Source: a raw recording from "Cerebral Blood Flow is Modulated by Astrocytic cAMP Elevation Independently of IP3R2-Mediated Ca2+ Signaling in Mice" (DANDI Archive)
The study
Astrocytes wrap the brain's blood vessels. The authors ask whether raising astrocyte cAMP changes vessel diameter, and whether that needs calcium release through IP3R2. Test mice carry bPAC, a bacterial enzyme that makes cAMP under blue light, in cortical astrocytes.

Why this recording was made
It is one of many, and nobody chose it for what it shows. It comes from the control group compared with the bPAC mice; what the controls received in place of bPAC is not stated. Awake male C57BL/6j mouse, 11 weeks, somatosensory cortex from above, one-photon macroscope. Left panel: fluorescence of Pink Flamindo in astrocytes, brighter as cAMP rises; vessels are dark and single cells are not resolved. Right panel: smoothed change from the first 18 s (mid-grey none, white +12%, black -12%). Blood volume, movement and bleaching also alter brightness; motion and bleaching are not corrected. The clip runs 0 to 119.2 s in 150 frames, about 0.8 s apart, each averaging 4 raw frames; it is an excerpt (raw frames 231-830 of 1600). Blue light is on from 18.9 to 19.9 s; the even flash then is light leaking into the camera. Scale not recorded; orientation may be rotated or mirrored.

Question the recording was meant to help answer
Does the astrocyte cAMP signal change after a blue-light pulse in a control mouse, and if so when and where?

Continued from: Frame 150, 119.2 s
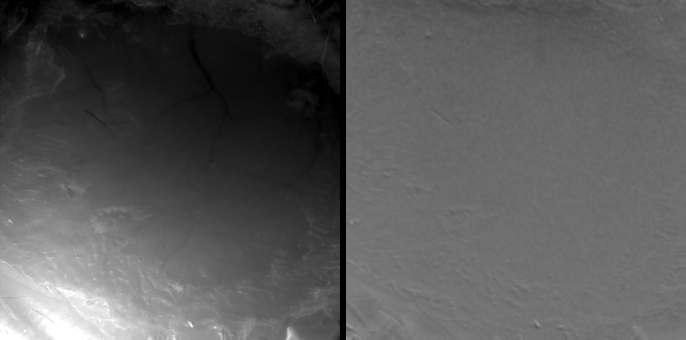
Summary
Astrocytes set their cAMP level by balancing its synthesis against its breakdown, and their endfeet place that signal beside blood vessels. Here Pink Flamindo's pooled glow is seen through moving, blood-filled tissue. Before the pulse, the cortex brightens by up to 2% with pale vessels around 2-8 s, probably from brain movement, then dims while the large vessel darkens by 18.4 s, consistent with more blood. At 19.2 s the field jumps 7 points, to 6% above average, mostly leaked blue light. It is 3.5% high at 20.0 s, when a brain shift coincides with remaining leak, 1% high at 20.8 s and near zero by 22.4 s.

Further bouts at about 26-31, 42-45, 48-50, 64-67, 72-75, 102-103 and 115-118 s lift the tissue by 1-3 points and turn many vessels pale together, with paired edges that suggest displacement and blur. Between them, vessels darken and fade over several seconds, probably from vasomotion or refilling after movement. Tissue ends about 2% low at 119.2 s. No astrocyte territory shows a separable, lasting cAMP rise.

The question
Answered for this recording, within limits: I see no sustained astrocyte cAMP rise after the pulse, anywhere in the cortex, for almost 100 s. The field is back near zero 2.5 s after the light ends and back at its pre-pulse 1% below average by 24.8 s. The later brightenings come with paling vessels and resemble the pre-pulse bout; tissue brightness and trunk contrast rise and fall together throughout (correlation about 0.94). Any steady change separate from them is no more than about half a percent.

Comparison recordings support this. In a bPAC mouse the same measure stays about 11% above baseline for more than 15 s and returns only near 95-100 s, so a response of that size would be obvious. A repeat in the same awake mouse is back at baseline by 20.0 s, and two other awake controls average within about 0.6% of baseline over 22-34 s. Under anaesthesia this mouse's bouts are absent (brightness scatter 0.07% against 0.8%), which fits movement or arousal as their source, and the signal still dims by about 1%, so the slow dimming needs no fall in cAMP.

A change during the flash, or a very small one later, could be hidden by leak, movement, blood or bleaching. The brain shift at 20.0 s may be a startle or coincidence; one pulse cannot tell.

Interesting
1. Probable movement bouts leave no lasting astrocyte signal. In other work 3-5 s of noradrenergic stimulation, or an air puff, gave no significant Pink Flamindo rise, whereas stimulation beyond 10 s did (PMC6981284), so these bouts may simply be too brief. I am fairly confident about displacement, less sure about cAMP. Tracking behaviour, adding a cAMP-insensitive red reference and a noradrenaline sensor, and correcting for haemoglobin would test this.

2. The long fine vessel pales and recovers about 1-1.5 s after the trunk in bout after bout (67.2, 75.2 and 104.0 s are clear cases), while vessels elsewhere in the field follow the trunk without delay. It also darkens first, at 37.6 s. It may belong to another vascular segment that empties and refills later. Confidence is moderate, because uneven focus could contribute. Diameter imaging with a plasma dye and motion correction, plus artery-vein identification, would test it.

3. At 20.0 s the tissue remains bright while vessel contrast almost vanishes. Leaked light, which leaves vessels dark, and movement, which makes them pale, probably cancel. A brief effect of blue light on the sensor is not excluded, but in cultured cells blue light alone hardly changed Pink Flamindo (PMC5544736), and under anaesthesia a 3 s pulse left only about 0.3% for some 15 s. Pulses over sensor-free tissue and a cAMP-insensitive Pink Flamindo mutant, imaged with faster, timed frames, would show what that small remainder is.

